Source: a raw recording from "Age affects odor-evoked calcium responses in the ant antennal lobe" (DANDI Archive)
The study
The authors image odour-evoked calcium signals in the antennal lobe of living clonal raider ants (Ooceraea biroi) and ask whether odour coding differs between young, nurse-like ants (about two weeks old) and older, forager-like ants (about two months old). Ants received one of five general odorants, one of two alarm pheromones, or paraffin oil solvent; odours were at 3% or 48%.

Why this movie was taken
It is one of many recordings in that comparison and was not chosen for what it shows. A 60-day-old worker (clonal line B; ie1-DsRed, ObirOrco-QF2, 15xQUAS-GCaMP6s) was given 48% 4-methyl-3-heptanol, an alarm pheromone, triggered from 2.4 to 7.4 s. GCaMP6s reports calcium in Orco-positive olfactory sensory axons in the glomeruli. Right antennal lobe, two-photon; up is lateral, right anterior. Top row: mean of 4 planes 25-70 µm deep; bottom row: 85-130 µm. Left: fluorescence; right: dF/F against the first 3 volumes (dark grey none, brighter a rise, black a fall). 40 volumes, 1.21 s apart, 0-47.18 s; 0.385 µm per pixel. Only 8 of 33 planes are used. Planes were aligned in x and y; depth motion and bleaching are uncorrected, and can cause mottling, flicker or slow dimming.

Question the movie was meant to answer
Does calcium in the antennal lobe change around the odour pulse, and if so where, when and for how long?

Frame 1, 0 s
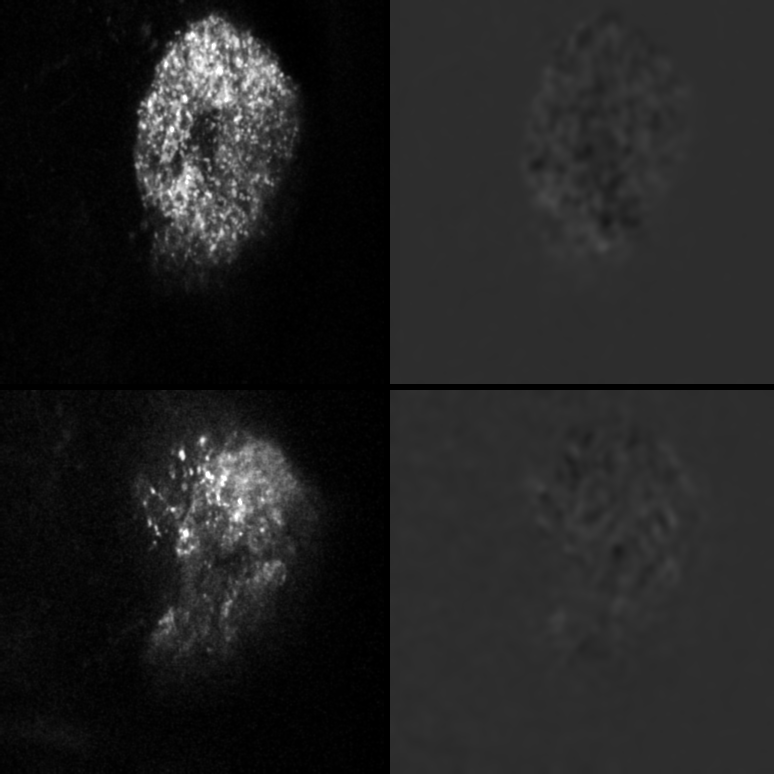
The antennal lobe is the ant's first olfactory relay. Sensory neurons in the antenna send their axons into glomeruli, where they synapse onto projection neurons and local interneurons. Odorant receptors work with the co-receptor Orco as ligand-gated cation channels, so a matching odour depolarises the neuron and calcium enters its axon terminals. In insects generally, neurons sharing a receptor converge on the same glomerulus, so the pattern of active glomeruli represents the odour. Clonal raider ants have about 500 glomeruli, and earlier work in this species found that alarm pheromones activate only a few. The experiment asks whether an older, probably forager-like worker shows such a focal response to 4-methyl-3-heptanol.

The axons are now at rest, over 2 s before the pulse. GCaMP6s in their terminals gives baseline light throughout the superficial lobe, densely punctate around a dimmer centre that is probably neuropil or tracts with few Orco axons. Deeper, labelled terminals are patchier, with bright spots posterolaterally that may be axon varicosities or strongly expressing fibres; brightness alone does not show activity. No glomerulus-shaped patch stands out in dF/F. The faint mottling is best read as noise and slight motion, and this volume also belongs to its own baseline.

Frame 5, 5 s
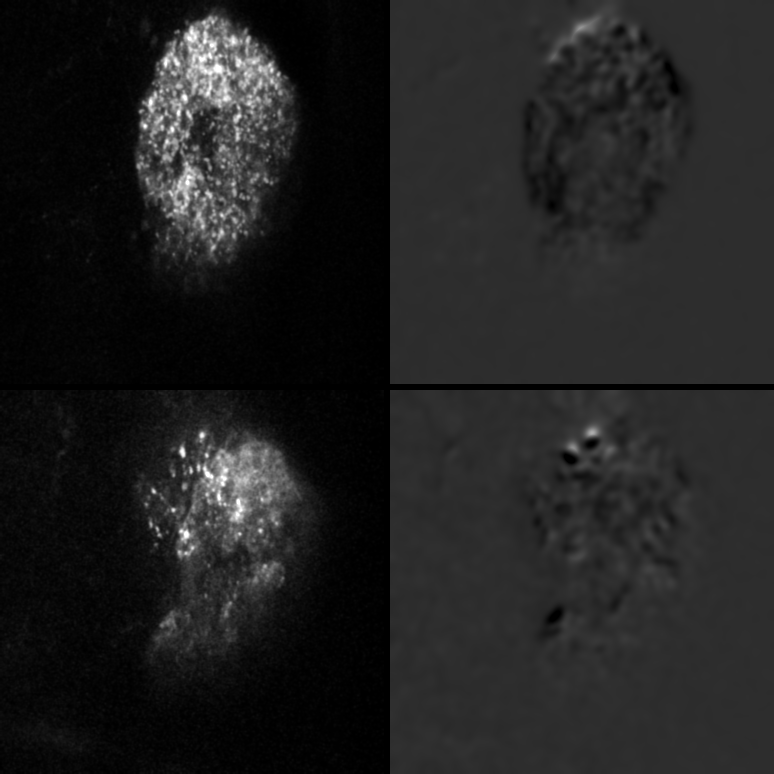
The brain has moved slightly inside the head, and about 2.6 s after the odour trigger no glomerulus shows a convincing calcium rise. In the deep lobe, bright posterolateral axon spots each give a rise directly lateral to a fall, as expected when a fluorescent structure shifts sideways. The superficial lobe agrees, brightening along its lateral rim while its anterior and posterior margins darken. Muscle contraction or haemolymph pumping could cause this; a startle to the pheromone is possible, but the timing alone cannot show it.

The isolated fall in the deep posteromedial patch has no bright partner. Odours can inhibit some insect sensory neurons, but this spot was already faintly dark before the pulse, so terminals leaving the sampled planes are likelier. The mild posterolateral dimming one volume earlier probably has the same cause.

The axons may not yet have responded, because odour must travel to the antenna and GCaMP6s rises slowly. A small response could also be hidden by the motion or lie in unsampled planes.

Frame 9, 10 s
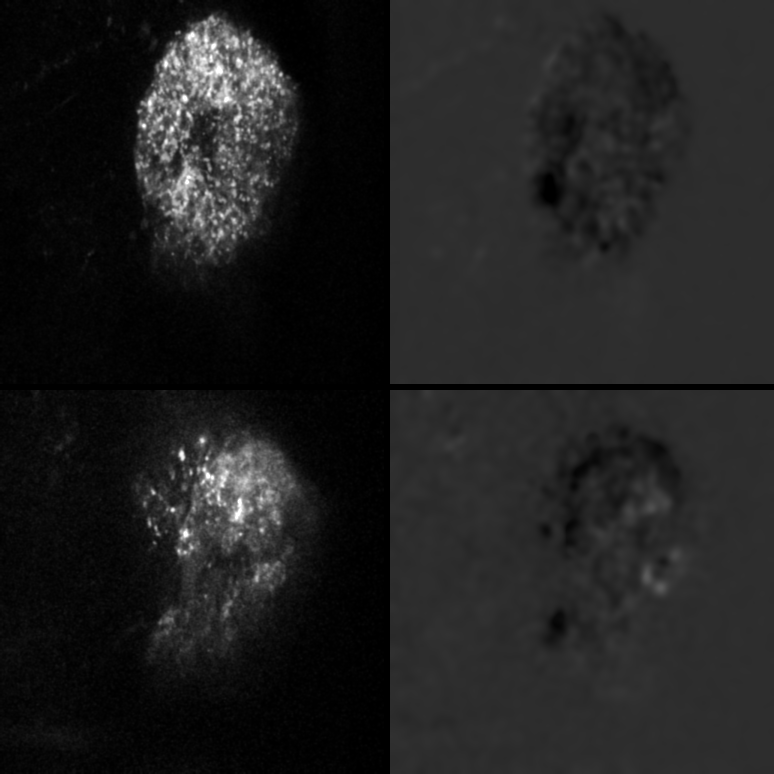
A small group of axon terminals in the anteromedial part of the deep lobe is probably responding to the pheromone. A weak rise there becomes a ring around a dark centre by about 7 s, persists at 8 s and is brighter at 10 s, over 2 s after the pulse ended. In a second trial of this ant with the same odour, a similar ring rose in the same place, whereas ethanol left that spot flat or slightly dark. Two other older workers given this odour at 48% also lit a compact anteromedial group soon after onset. Probably, neurons sharing a receptor for this alcohol are filling one or two glomeruli with calcium; sensory axons lying in a glomerulus's outer layer could make it look hollow.

The brain also moved back and forth: the paired posterolateral signals vanished at 6 s, returned at 7 s and are now gone, confirming displacement. The ring persists through this, so sideways motion alone is unlikely. The deep lateral and posterior rim now darkens as an anterior patch brightens, and a superficial posteromedial fall has deepened. These opposing changes suggest tilt or depth drift, which could add to the signal, although the anterior patch may be a second responding glomerulus. No response is evident superficially.

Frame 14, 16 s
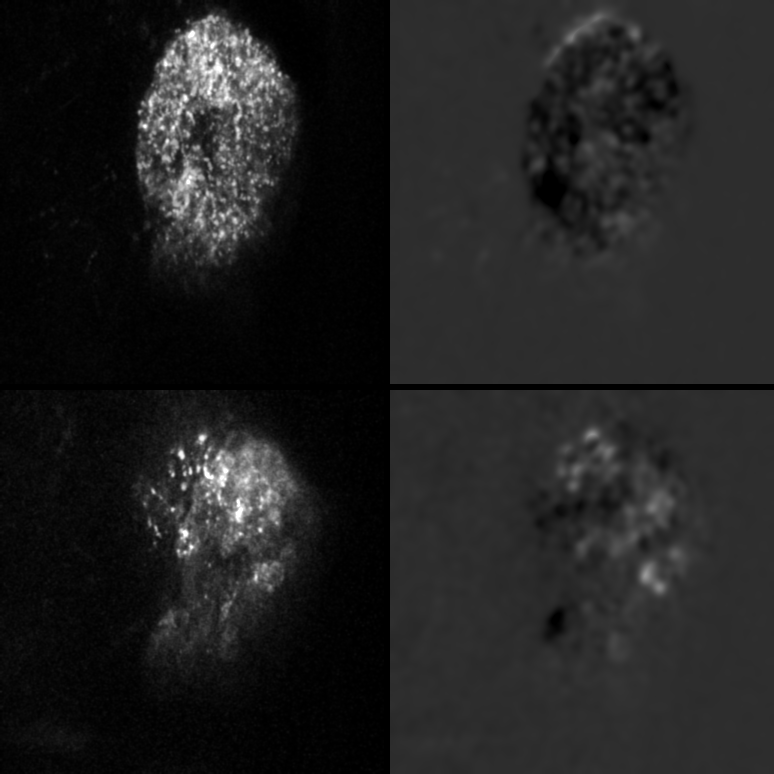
The anteromedial terminals in the deep lobe keep gaining GCaMP6s signal more than 8 s after the pulse ended: their brightest spot has climbed from about 17% above baseline at 10 s to about 46%. The climb is fairly steady while the brain jerks, which suits accumulating calcium better than tissue jumping between positions. At 11 s the posterolateral axons showed the same paired displacement as at 5 and 7 s, yet the anteromedial region was about 24% up instead of about 5%. So tissue position alone does not explain it, although slow depth drift could still contribute. Such a long response is plausible here: two other workers given this odour kept strong signals for tens of seconds, and some fly sensory axons also respond well past odour offset (PMC5960692). Lingering odour or slow calcium clearance could sustain it.

The anterior patch has risen alongside, to about 25%, and may be a second responding glomerulus, though falls posteromedially at both depths show that displacement also acts. The ring is now mainly two bright spots with a weaker third across the dark centre.

The posterolateral axon spots are probably not responding. Mixed rises and falls at 11 s gave way to dimming until 15 s, then many spots brightened together within one volume. The superficial lateral rim brightens at the same moment, pointing to lateral tissue movement. The superficial lobe shows no convincing focal calcium rise.

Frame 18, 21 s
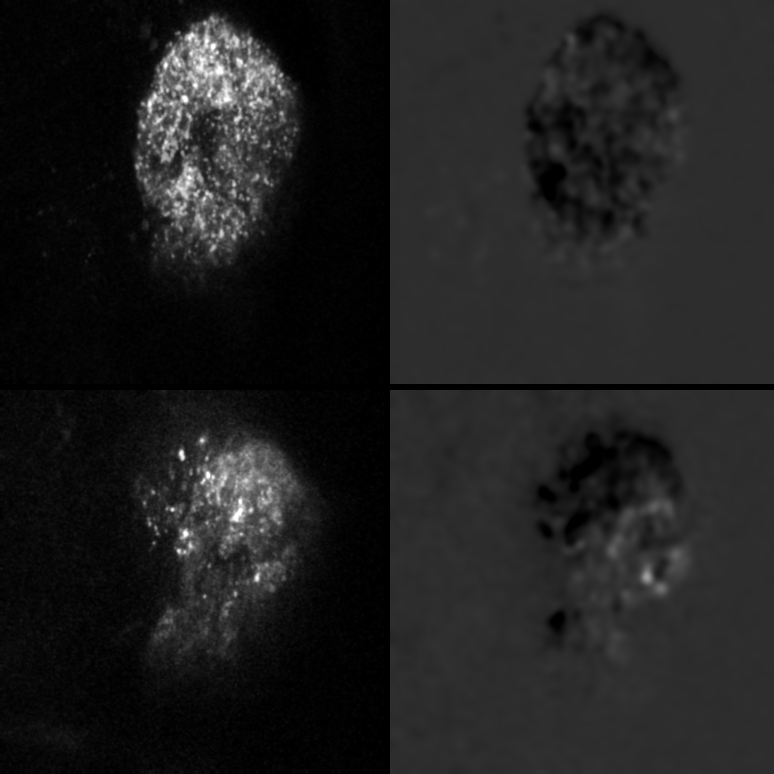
The deep lobe has moved again, carrying posterolateral axons away from where they lay at baseline. Their raised signal faded over about two volumes, then split at 19 s into rises on the lateral side and falls on the medial side, and is now a broad fall extending along the lateral rim. Many separate terminals changing together, in that sequence, point to displacement with probable depth change or tilt, rather than odour-evoked inhibition. The superficial lateral rim loses its rise by 21 s, which fits. The deep posteromedial fall nearly vanished at 18 s and returned a volume later, supporting motion there too.

The anteromedial terminals remain raised more than 13 s after the pulse, again around a dark centre. Their signal peaked at about 17 s and has begun to sink slowly, and it barely changed while the posterolateral axons swung from a rise to a deep fall. That independence supports calcium in these terminals, while their outline, which has alternated with the brain's position, probably depends on how the planes cut the structure. The anterior patch has fallen to roughly half its height at 16 s. The superficial lobe still shows no convincing focal rise.

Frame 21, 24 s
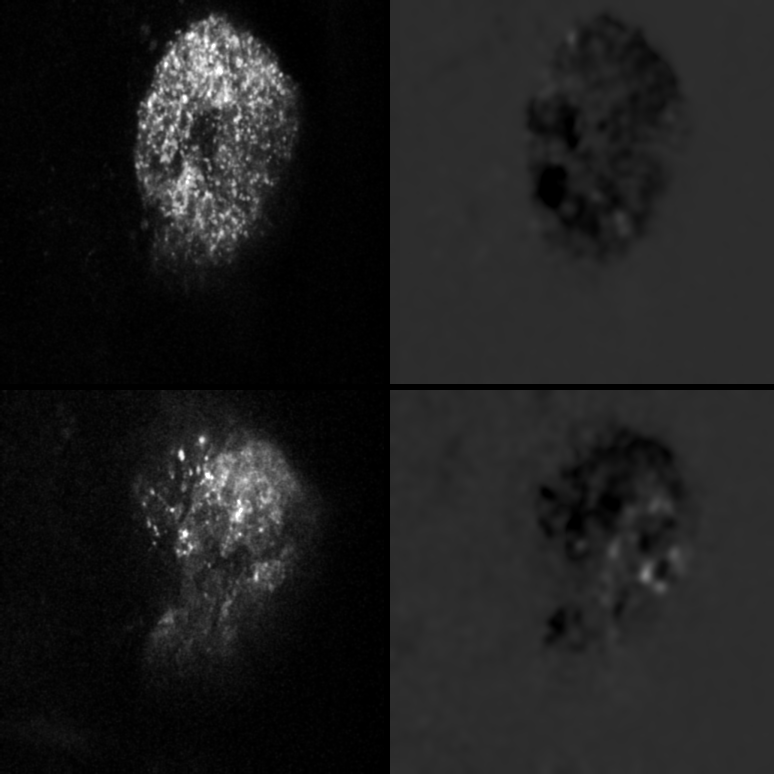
The anteromedial terminals of the deep lobe still hold a raised GCaMP6s signal almost 17 s after the pulse ended, but they are fading: the region is at about 18%, from a peak near 33% at 16-17 s. The anterior patch beside them has faded faster and is breaking up. A gradual rise followed by a gradual fall is what a slow odour response would give, and the separate rates could mean two glomeruli clearing calcium differently. Tilt or deformation could also move neighbouring glomeruli through the planes by different amounts. Other workers given this odour show similarly slow clearance, so the long time course does not itself count against a response.

The brain made another brief lateral movement at 23 s: the posterolateral axon spots split into lateral rises and medial falls, then lost that pairing within one volume. At 23 s these axons lay much as they had at 5 and 7 s, yet the anteromedial region stood near 27% instead of about 5%, so sideways position alone does not set its brightness.

A fall in the middle of the deep lobe has deepened, and the superficial posteromedial fall has broadened. Local interneurons can inhibit sensory terminals in other insects, but such late onset favours tissue shift or bleaching.

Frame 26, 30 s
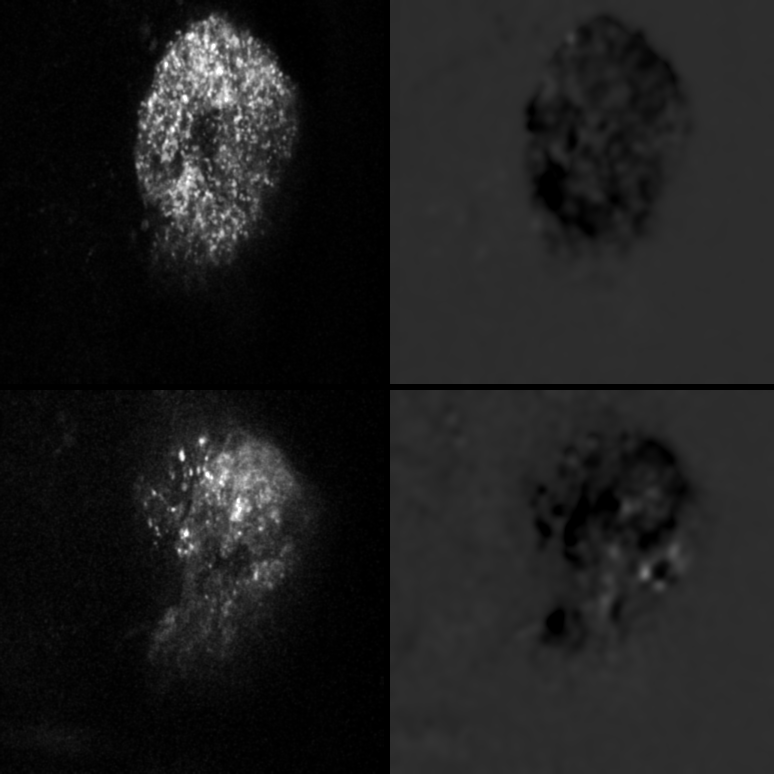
The brain keeps shifting inside the head, and the antennal lobe gives no clear new odour response. The deep posterolateral axon spots began to brighten at 27 s, were brightest at 29 s and were dim again at 30 s. A return within one volume suits tissue snapping back better than calcium clearing from many glomeruli together. The superficial lateral rim also brightened at 28 and 29 s, but not at 27 s, when the deep spots had already changed. The two depths therefore do not always move in step. The lobe may be tilting or deforming, or a quick twitch may fall between the scanning of shallow and deep planes.

The anteromedial terminals remain raised about 23 s after the pulse but have clearly weakened: the region is at about 10%, roughly a third of its peak at 16-17 s, and the anterior patch has gone. This slow decline suits calcium clearing from terminals that answered the odour. Falls in the middle of the deep lobe and posteromedially at both depths persist or spread, so tissue drift, possibly with bleaching, must also lower what is measured there and makes the true rate of clearance uncertain.

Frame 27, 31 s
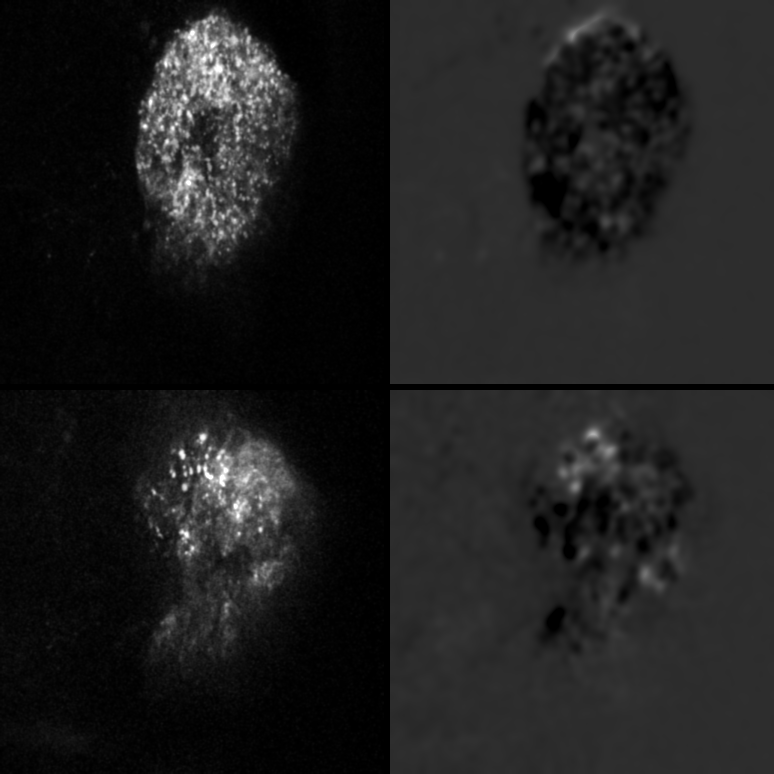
The antennal lobe has moved laterally again, bringing bright posterolateral axon terminals back into the deep planes within one volume. Many separate spots brighten together while neighbours posterior and medial to them stay dark, and the superficial lateral rim gains a thin rise in the same volume. Shallow and deep tissue therefore moved in step this time, unlike at 27 s. More spots also become visible in the fluorescence itself, so tilt or a depth change probably accompanies the sideways shift. Some 24 s after the pulse, a fresh odour response is unlikely.

The deep anterolateral fall eases in the same step, so much of it came from tissue position, since bleaching would not reverse that fast. The anteromedial terminals remain modestly raised, but their dark centre has weakened with the movement. The centre's depth therefore depends at least partly on tissue position, even if calcium sets the underlying rise.

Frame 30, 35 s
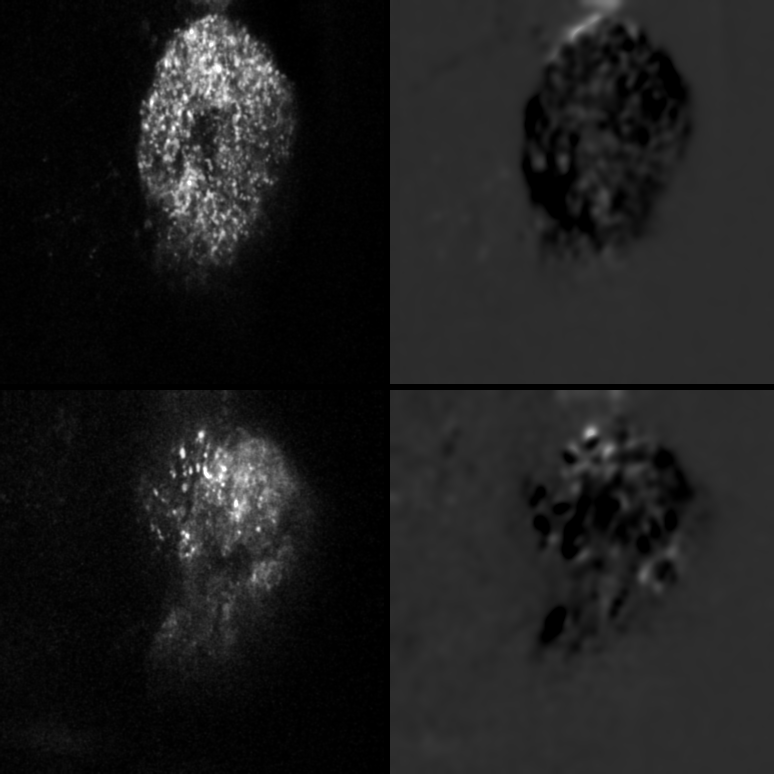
The antennal lobe stayed displaced for about two more volumes, then moved abruptly at 35 s, and no terminals show a convincing new odour response. The deep posterolateral axon spots were brightest at 33 s and a little weaker at 34 s. By 35 s most had lost their rise, and several split into lateral rises beside medial falls, the pairing expected when bright varicosities slide sideways.

Falls deepen in the same volume through the middle of the deep lobe, along its anterolateral rim and around the superficial margins. Such broad dimming within 1.2 s is too sudden for bleaching, and depth movement or tilt explains it better than synchronous inhibition. A faint glow also appears just lateral to the lobe at both depths, probably labelled tissue or scattered light carried into view. The superficial lateral rim stays raised, so the two depths again differ.

The anteromedial terminals remain raised nearly 28 s after the pulse, though the jolt roughly halves the region's signal, from about 17% to 9%, and sharpens its dark centre. So tissue position modulates these terminals on top of the slow decline.

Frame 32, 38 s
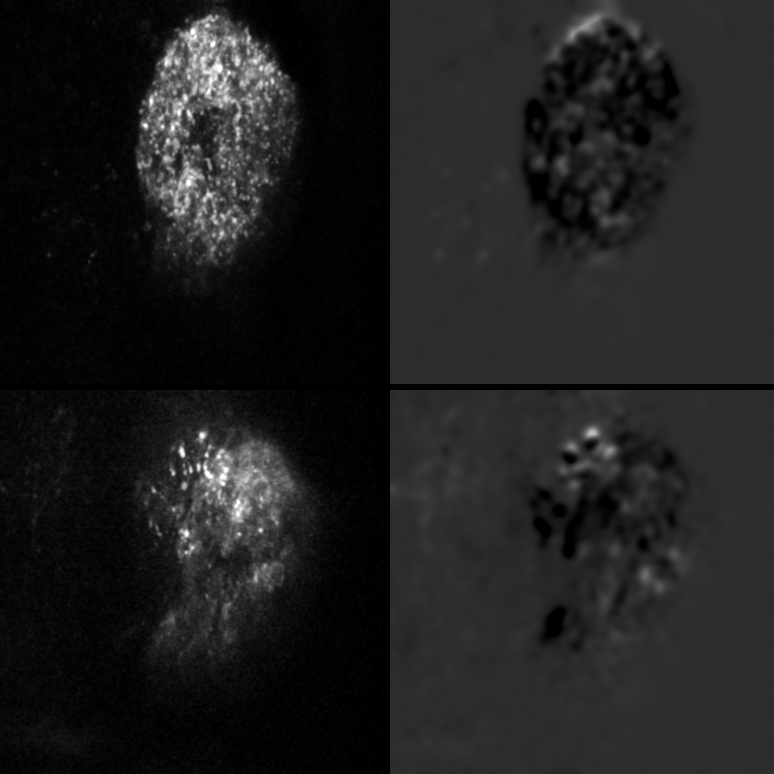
The antennal lobe partly recoils from the jolt at 35 s, and again no terminals show a convincing new odour response. By 36 s the deep posterolateral axon spots have traded their paired rises and falls for a weak, general rise. The pairs return at 38 s, lateral rises beside medial falls, so the varicosities have slid sideways again. The superficial lateral rim weakens and rebrightens in step, while the glow beyond the deep lobe vanishes within one volume.

Falls in the anterior half of the deep lobe and along its anterolateral rim largely lift by 38 s, whereas posterior and posteromedial falls remain. Bleaching cannot reverse, and such uneven recovery suggests tilt or deformation.

The anteromedial terminals drop almost to baseline at 36 s and recover to about half their peak at 38 s, some 30 s after the pulse, with the dark centre partly filled. So abrupt a dip and return follows tissue position, not calcium, but the recovered level still fits the tail of a slow response.

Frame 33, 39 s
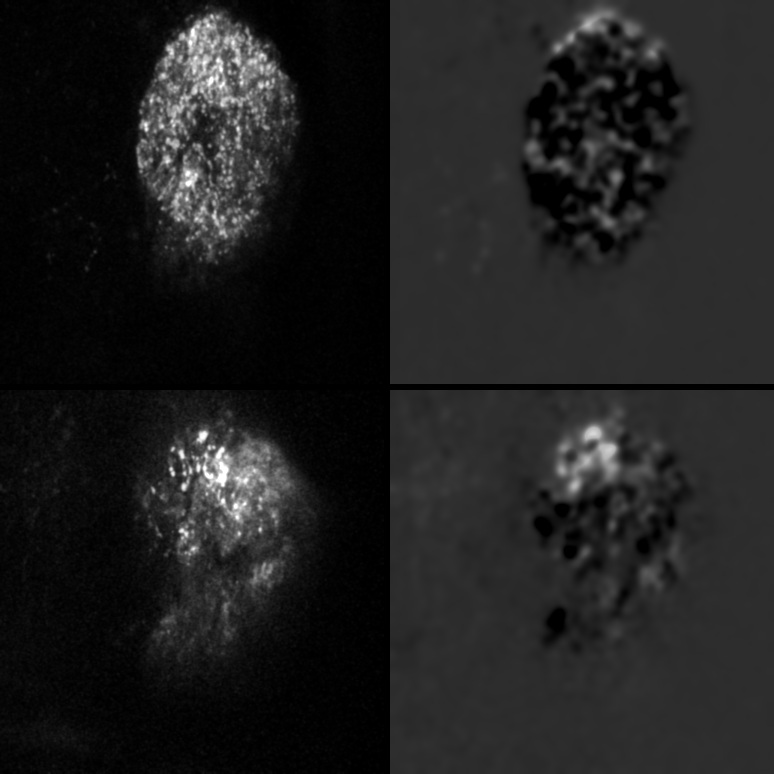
The antennal lobe has jerked again, and the deep posterolateral axons now give their strong collective rise without a convincing new odour response. At 38 s these varicosities were split into lateral rises and medial falls; one volume later the falls have shrunk, most spots have brightened together, and more appear in the fluorescence itself. As at 31 s, that suggests tilt or a depth change bringing labelled axons into the planes, some 32 s after the pulse.

The superficial lobe moves in the same volume. Its lateral rim brightens and extends posteriorly, while falls deepen and interlace with small rises across the rest. That grain is finer than a glomerulus-shaped patch, so it fits displaced puncta better than inhibition of particular receptor channels.

The anteromedial terminals weaken modestly, their distinct spots softening into a dim patch as the dark centre fills. The loss coincides with the jolt, so it probably reflects position, but it is smaller than the dip at 36 s, when the posterolateral axons were only weakly raised. The two groups are therefore not simply trading places, and this change says little against an earlier odour response.

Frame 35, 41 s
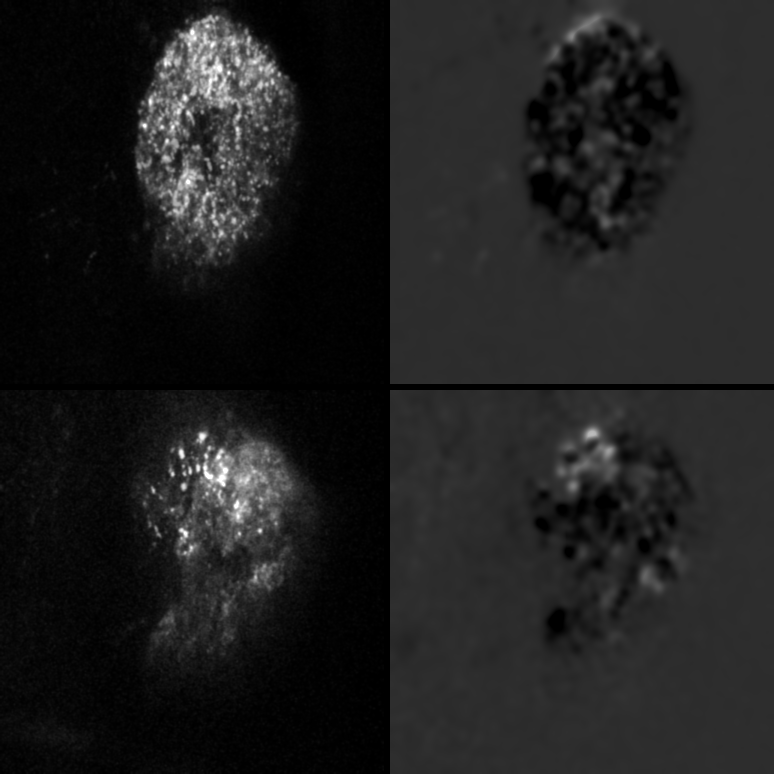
The antennal lobe holds its displaced position for one more volume and then partly slides back by 41 s, with no convincing new odour response. The deep posterolateral axons keep their collective rise at 40 s and weaken together at 41 s, except for one spot near the lateral edge that stays bright. Falls in the middle of the deep lobe spread and merge in the same step, and a thin fall returns along the anterolateral rim.

The superficial lobe moves too. Its widespread falls ease, which bleaching cannot do, and its lateral rim rise thins. The axon-poor centre looks larger in the fluorescence as a bright spot beside it fades, so the planes probably now cut a different depth.

The anteromedial terminals, which dimmed with the jolt at 39 s, had already recovered by 40 s while the lobe was still displaced. They keep a distinct bright spot beside a dark one at 41 s, about 34 s after the pulse. Their small dips therefore do not follow the posterolateral shift alone, and a weak residue of the earlier rise remains at less than half its peak.

